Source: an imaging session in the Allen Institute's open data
# The neuron that was meant to fetch the water answered the licking

One neuron in a mouse's motor cortex was given control of a water spout. The brighter its calcium signal, the faster the spout slid towards the mouth. The mouse collected water on 83 of 95 trials, which looks like mastery of a brain-computer interface.

The neuron tells a different story. It ignored the start cue, stayed near baseline for most of the spout's journey, and peaked 0.4 seconds after the water came, when its activity could no longer move anything. It followed licking, with or without water, so early licks gave the spout a small final push. Its resting signal from before the task would have fetched the spout at least as well as its signal during the task. For five minutes late in the session it did run higher, which kept the water coming as the task grew harder, but it stayed high between trials too and lengthened the waits.

## The circuit and the task

The cells lay 150 micrometres deep in primary motor cortex, in upper layer 2/3, in a water-restricted, ten-month-old female mouse. Excitatory neurons in this layer combine sensory and thalamic input, excite one another, and drive the deeper cells that carry commands out of the cortex. Here they made the calcium indicator GCaMP8s tethered to ribosomes, a design known to keep the signal in cell bodies and out of the surrounding mesh of axons and dendrites (Grødem and colleagues, 2023). They also carried a light-gated channel, but no stimulation was scheduled. Twenty-four hand-picked cells were imaged 58 times a second, through 104 seconds of rest and 20 minutes of task. Responses below are percentage changes in brightness, with no later correction for movement or background light, and ± marks a standard error.

Each trial began with a sound. Whenever one chosen neuron, the conditioned cell, was brighter than a threshold, the spout advanced. The link was imperfect, freezing in brief stalls for nearly a fifth of the approach time. If the spout covered 7 millimetres within 10 seconds, a lick in the next two seconds released water. Licks registered only when the tongue touched the spout. After a reward and a three-second pause, the cell had to fall quiet briefly before the next trial could start. The gain, meaning spout speed per unit of brightness, was cut five times and ended at 45% of its starting value. The spout arrived on 87 trials, and on four of these the mouse did not collect. How much training she had already had is unknown.

In published work on this task, mice raise the conditioned cell's activity within tens of trials while most neighbours change little. The cell comes to fire bursts that cover most of the spout's travel in the last second before reward (Daie and colleagues, 2026, a preprint). This session largely departs from that pattern.

## The conditioned cell peaks too late to help

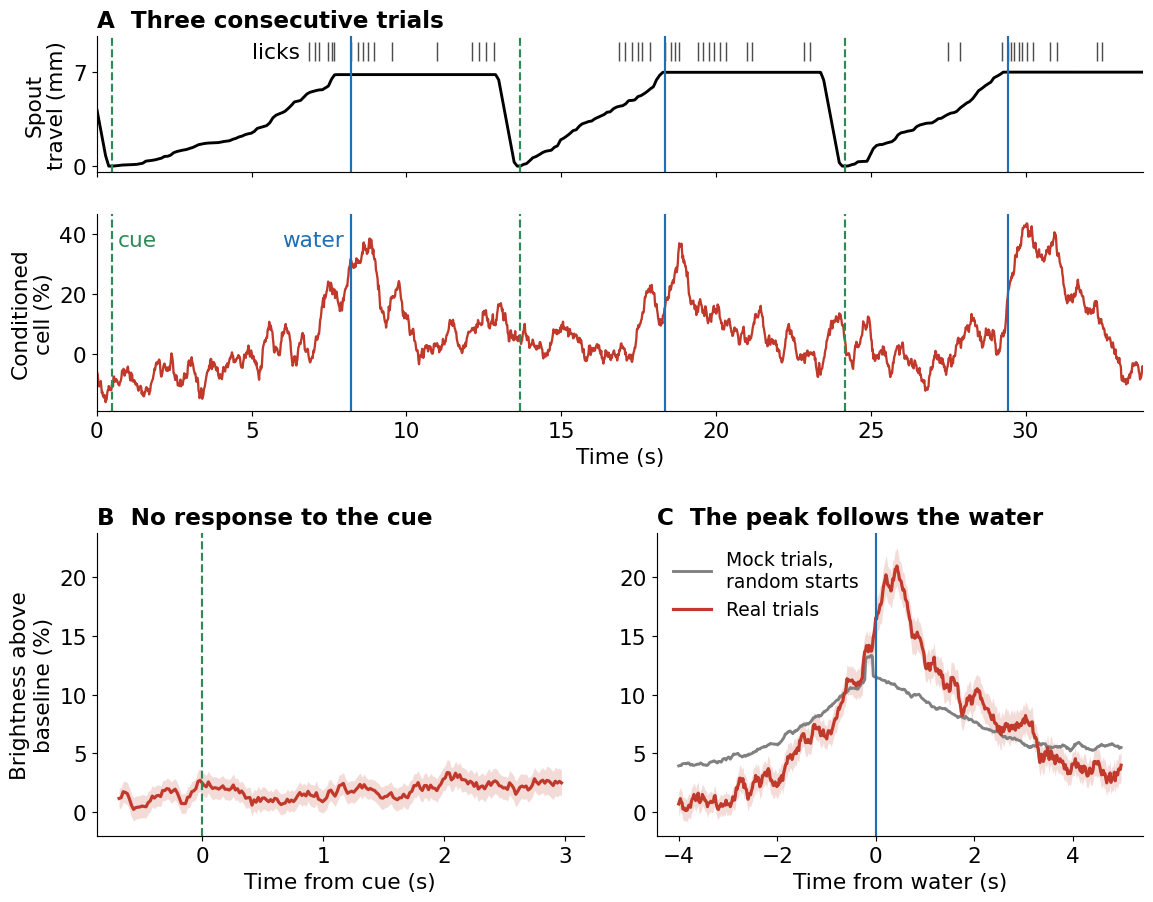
The start cue changed the conditioned cell's brightness by 0.0 ± 0.7%, and none of the other 23 cells responded to it detectably. During the approach, which typically took 5.6 seconds, the conditioned cell averaged only 3.6% above its baseline. The spout crept in, covering a median 26% of its travel in the last second. The cell then reached its peak, 21% above baseline, about 0.4 seconds after the water.

The cell did climb before the water, and that climb could be mistaken for effort. But a trial ends when enough activity has accumulated, so any fluctuating cell will tend to be bright near the end. In mock trials, which apply the same rule to the same cell from arbitrary starting times, it stood 10.6% above baseline in the final second. In real trials the figure was 10.5%. Both figures include the cell's response to licking, and without it both fall to about 6%. The difference came in the second after the water: 17.7% in real trials against 10.5% in mock ones, more than in any of 300 mock sessions.

The cell's strongest drive therefore seems to come from something the animal does once the spout is close. The lack of a cue response may partly reflect the choice of cell, since the published protocol favours cells that respond weakly at trial start.

## It follows licking, and water adds little

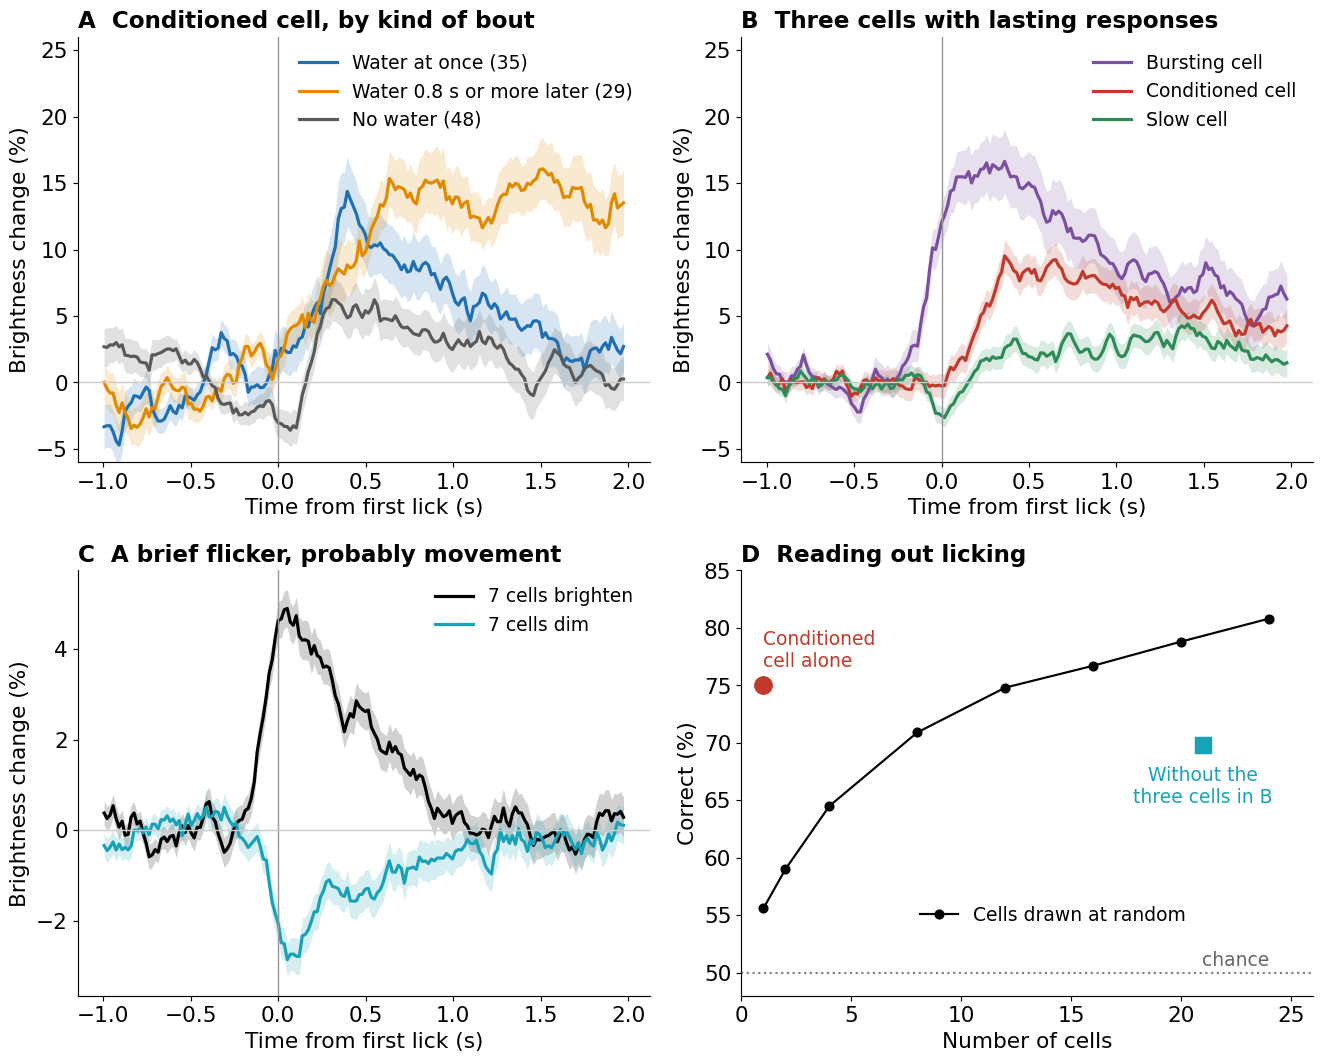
The mouse often started licking before the spout had finished its journey, and sometimes licked it between trials. This separates licking from reward. Across 159 bouts, the conditioned cell reached half of its response 0.22 seconds after the first tongue contact.

When water came almost at once, the cell rose by 10 ± 2%. When water was still at least 0.8 seconds away, it rose by 11 ± 2% before any had come. In shorter bouts that brought no water, it rose by 5 ± 1%. Water delivered in the middle of a bout added only 1 ± 2%. Lick times predicted 24% of the cell's fluctuations in held-out stretches of the session, and adding the times of water improved this by less than one percentage point.

The link is not absolute. On eight trials the spout arrived and went untouched for at least a second. The cell stayed within 10% of baseline on seven, but stood 27% above it on the eighth. It also fluctuated during the rest period, and most of its variation in the task is unexplained by licks.

Neurons that encode licking are well known in the tongue and jaw region of motor cortex (Mayrhofer and colleagues, 2019). Since this cell lags the first contact, it is unlikely to launch the bout. My guess is that it receives touch signals from the mouth, a copy of the ongoing motor command, or input about the posture that accompanies drinking.

Through this cell, licking helped to pull the spout in, though only at the end. The first contact typically came with 85% of the distance already covered. On the 41 trials with an early start to licking, the spout sped up from 1.3 millimetres per second just before contact to 1.6 over the rest of its journey (p = 0.001). Without the cell's response to licking, the average approach would have taken about 0.4 seconds longer. Whether the mouse licked for this purpose or simply in anticipation is unknown.

## Two neighbours join in, and most cells do little

Only two other cells had sizeable, lasting responses to drinking that stood clear of the signal shared across the field. One was a bursting cell. It produced 68 of the 117 large transients seen in the whole sample during the task, counting rises of more than 40%, and its biggest reached 167%. Of its bursts, 71% fell within half a second of a lick, twice the chance rate. It rose at about the moment of first contact, some 0.3 seconds ahead of the conditioned cell, though tissue movement may contribute to that early edge. Yet it did not need water: during the rest period it burst about eight times a minute, more than twice its rate in the task. The other was a slow cell, which rose by about 5% during drinking and peaked 1.4 seconds into a bout.

The bursting cell and the conditioned cell had similar average responses after water, 18% and 16%, but reached them differently. The conditioned cell rose on 72 of 83 rewards. The bursting cell exceeded 30% on 17 rewards and stayed below 10% on 43. The sizes of their responses were unrelated from one reward to the next (correlation 0.01). A single shared drive that waxed and waned would have tied them together, so they may depend on different movements, or on different inputs.

Apart from a brief flicker described below, the remaining 21 cells changed by 3% or less during drinking. Three of these were plainly capable of strong firing: each gave four to nine large transients, the biggest reaching 130 to 160%. They may serve movements that were not measured. Eleven cells gave no large transient during the task, though two of them did at rest. This fits the sparse firing known in layer 2/3, although single spikes could easily have been lost in the noise.

## Licking can be read out, probably in part because it moves the brain

The conditioned cell alone distinguished half-second periods of licking from periods without it with 75% accuracy on held-out data, where chance is 50%. It was the best single cell, and the other 23 together did no better. Sets drawn at random from all 24 matched it at about twelve cells, and the full set reached 81%.

Yet the 21 cells without a clear lasting response still reached 70%, and much of that is probably mechanical. At the start of a bout, seven of them brightened and seven dimmed, by 1 to 6%. The two groups changed together, beginning about a tenth of a second before contact and recovering within about a second. Licking is a known cause of brain movement (Ryan and colleagues, 2020). Here the tissue shifted in depth by about 5 micrometres during drinking, and the field's overall brightness tracked depth (correlation 0.44). But that shift brightened nearly every cell, so it cannot explain the dimming.

The tissue also jolted slightly sideways as bouts began. Each cell's sensitivity to sideways shifts, measured away from licking, predicted its flicker well (rank correlation 0.85). Cell bodies slipping into and out of their measured outlines would give just this mirror-image pattern, though fast excitation and inhibition cannot be excluded.

The conditioned cell's response survives this suspicion. It began after the flicker and outlasted it. The cell's sensitivity to depth and sideways shifts predicts a rise of only about 4% during drinking, against the 16% observed. The rise was still 15% between moments at similar depth, and 13% with the shared signal taken out.

## The resting cell would have earned the water

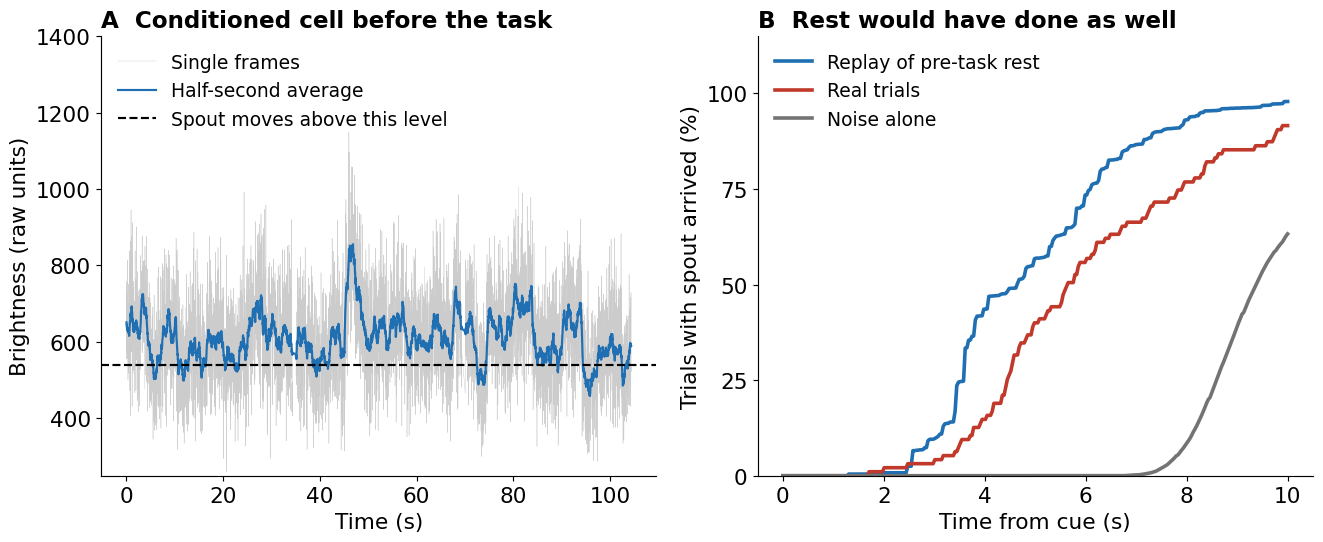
How did a cell that responds so late deliver the spout so reliably? Its threshold was low. In the published protocol the threshold sits at the cell's median resting brightness. Here it sat 11% below that, and the resting cell exceeded it 72% of the time.

Played through the same rules and gain cuts, the cell's pre-task resting signal would have delivered the spout on about 93 of 95 trials, in a median of 4.6 seconds. The real figures were 87 trials and 5.6 seconds. The comparison is credible because the same playback of the task signal typically reproduces the real arrivals to within about 0.2 seconds, although it leans on less than two minutes of rest. No bursts were needed, since a steady glow at the cell's average resting brightness would have delivered the spout every time. With the threshold at the median, the resting signal would have managed only about 63 trials.

Even measurement noise pushed the spout. Single frames scattered by about 16% of the cell's brightness, and because upward errors advanced the spout while downward errors never withdrew it, noise worked as a ratchet. A perfectly steady cell sitting at threshold would have delivered the spout on about 60 trials, including 94% of the first 60, taking around nine seconds each time.

The high success rate is thus no evidence that the cell was under voluntary control. It may also explain why no burst developed before the water. If the spout comes anyway, extra firing earns little extra reward, and a reward-driven learning rule has little to select. That is an interpretation, which one session cannot test.

## Five minutes of higher activity offset a harder task

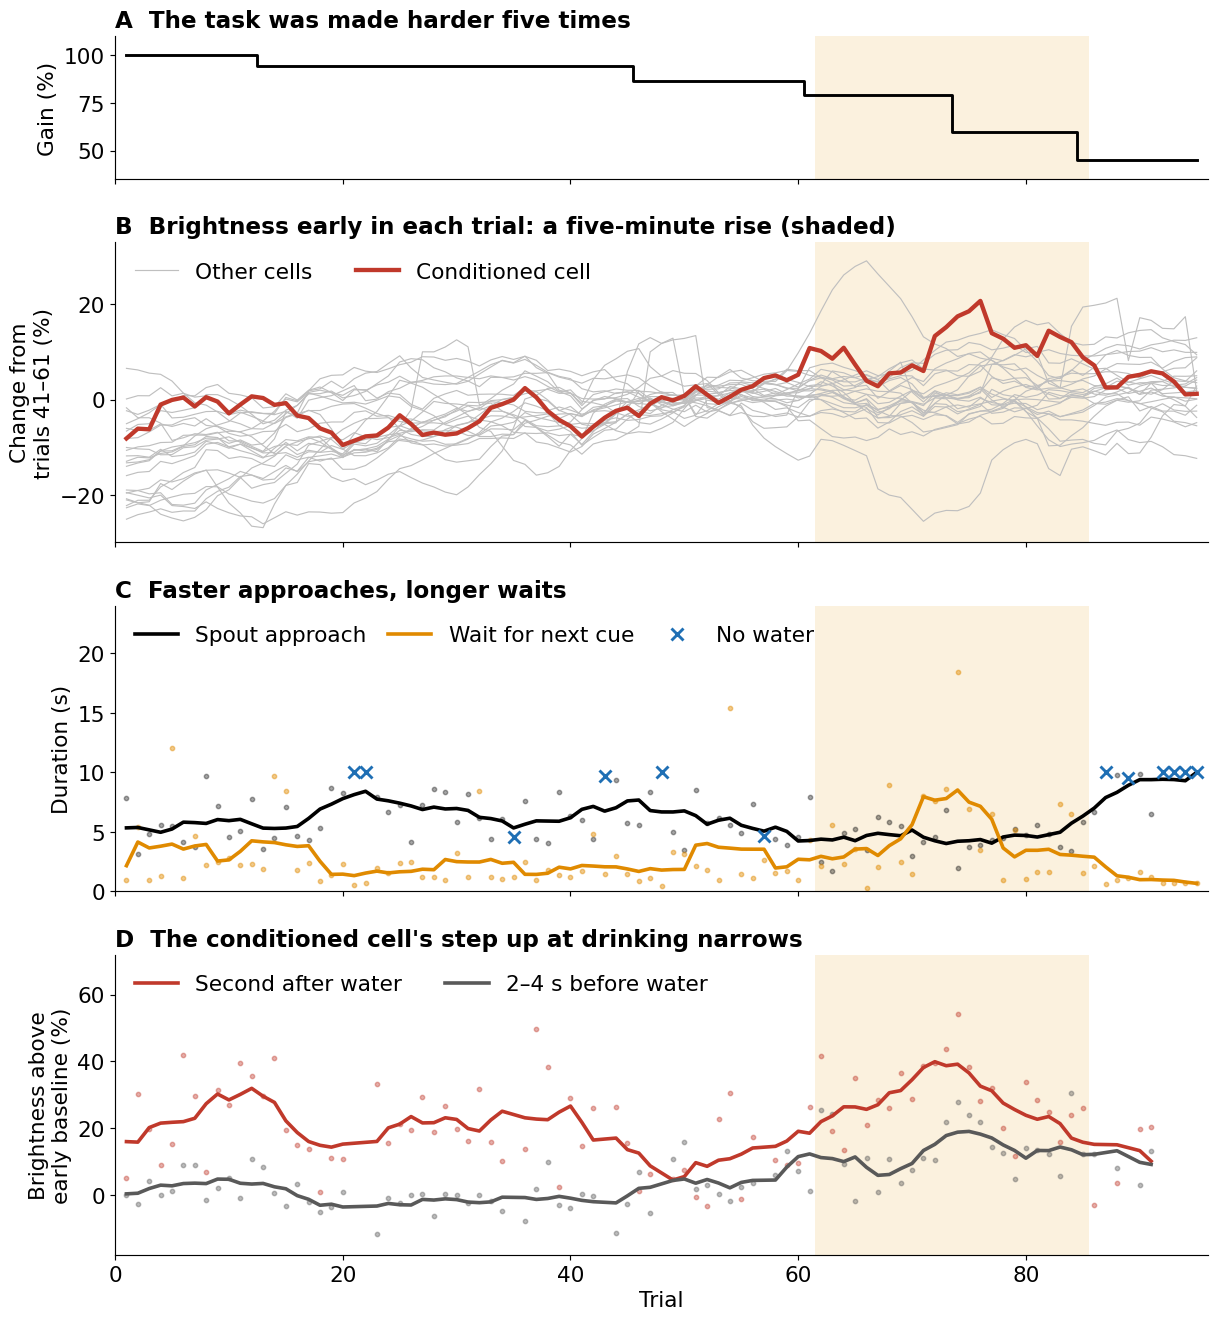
One stretch argues against a wholly passive cell. From trial 62, just after the third gain cut, to trial 85, the conditioned cell ran 12% brighter early in each trial than over the preceding 21 trials. The typical neighbour changed by less than 1%. The mean approach shortened from 6.3 to 4.4 seconds despite the falling gain, and all 24 trials were rewarded, against 18 of the previous 21. At its earlier level the cell would have taken about 7 seconds and missed four or five of these trials.

But the cell had not become responsive to the cue. It was brighter throughout, including between trials, when it had to fall quiet before the task could continue. The mean wait for the next cue grew from 2.6 to 4.8 seconds, a cost that also accompanied learning in the published work. A full cycle from cue to cue took 12.4 seconds before the rise and 12.4 seconds during it. Because failures stopped, rewards rose from 4.2 to about 4.9 a minute, matching the rate of the first 20 trials at about 70% of their gain.

A sustained increase in excitatory drive, recruited as the task grew harder, would produce this pattern. The rise persisted away from licking and at matched depth, and it reversed while a slow sideways drift of the tissue carried on. Against that reading, two earlier gain cuts brought no comparable rise, and the cell was only 5% brighter than before the task, while the typical neighbour had drifted up by 7%. In the same minutes one neighbour brightened by 14% and another dimmed by 16%, so the change was not unique to the rewarded cell. The stretch was also picked out after the fact. Compensation, a change in posture or arousal, and a local shift of the tissue all remain possible.

After the last gain cut the cell dimmed by 8%. Only four of the final ten trials were rewarded, and on five the spout fell short. On the last four it came within a millimetre of its goal, a distance at which the mouse had often licked before, and she never touched it. She may simply have had enough.

## The drinking response stands out less later on

The conditioned cell's activity around drinking coincided with every reward, so a simple rule that strengthens whatever is active at reward might have enlarged it. Instead the step up after water halved, from 22% in the first 40 trials to 11% afterwards. The brightness reached after water was on average unchanged. It was the level beforehand that rose, by 9%, against 6% in the typical neighbour. Nor was the change steady. The response nearly vanished between trials 46 and 60, and partly recovered near trial 70.

Less licking does not explain it, since the mouse made 7.0 licks around each early reward and 7.4 around each later one. Nor did responses fade everywhere: the bursting cell averaged 19% early and 18% late. A cell that is already more active may have less room to respond, or its input may adapt or depend on thirst. A duller possibility is that the tissue's drift, about 5 micrometres over the session, changed how much of this particular cell was measured.

## One trial reaches the next through lingering activity

The brighter the conditioned cell remained two to three seconds after water, the longer the next trial was held back (rank correlation 0.53), on one occasion by 18 seconds. The quiet rule makes this link almost inevitable, and it means that the cell's lingering activity worked against the mouse. Brightness left over just before a cue did help, predicting a faster approach (correlation with approach time −0.37, slow trends aside).

There was no sign that the circuit corrected its errors. After the 11 unrewarded trials that had a successor, the conditioned cell started about as high as after rewarded ones (3 ± 2% against 2 ± 1% above baseline), the spout came no sooner, and no neighbour reliably signalled the previous outcome. So few failures could reveal only a large effect. Successive approaches did resemble each other (correlation 0.39), but this almost vanished (0.08) once changes over minutes were set aside. The cell's state drifted slowly, with little evident adjustment from trial to trial.

## What this session adds

In this one mouse, the neuron wired to the spout already had a role, or at least a strong correlate, in drinking. Twenty minutes of reward did not turn that into a response to the cue or a burst that drove the spout home. The measured facts are its late, lick-locked response, the sufficiency of its resting signal, and one temporary rise that kept rewards coming as the gain fell, at the price of longer waits. My guess is that the level of such a cell's activity is easier to shift than its timing, and that timing changes only when the animal cannot get its water otherwise.

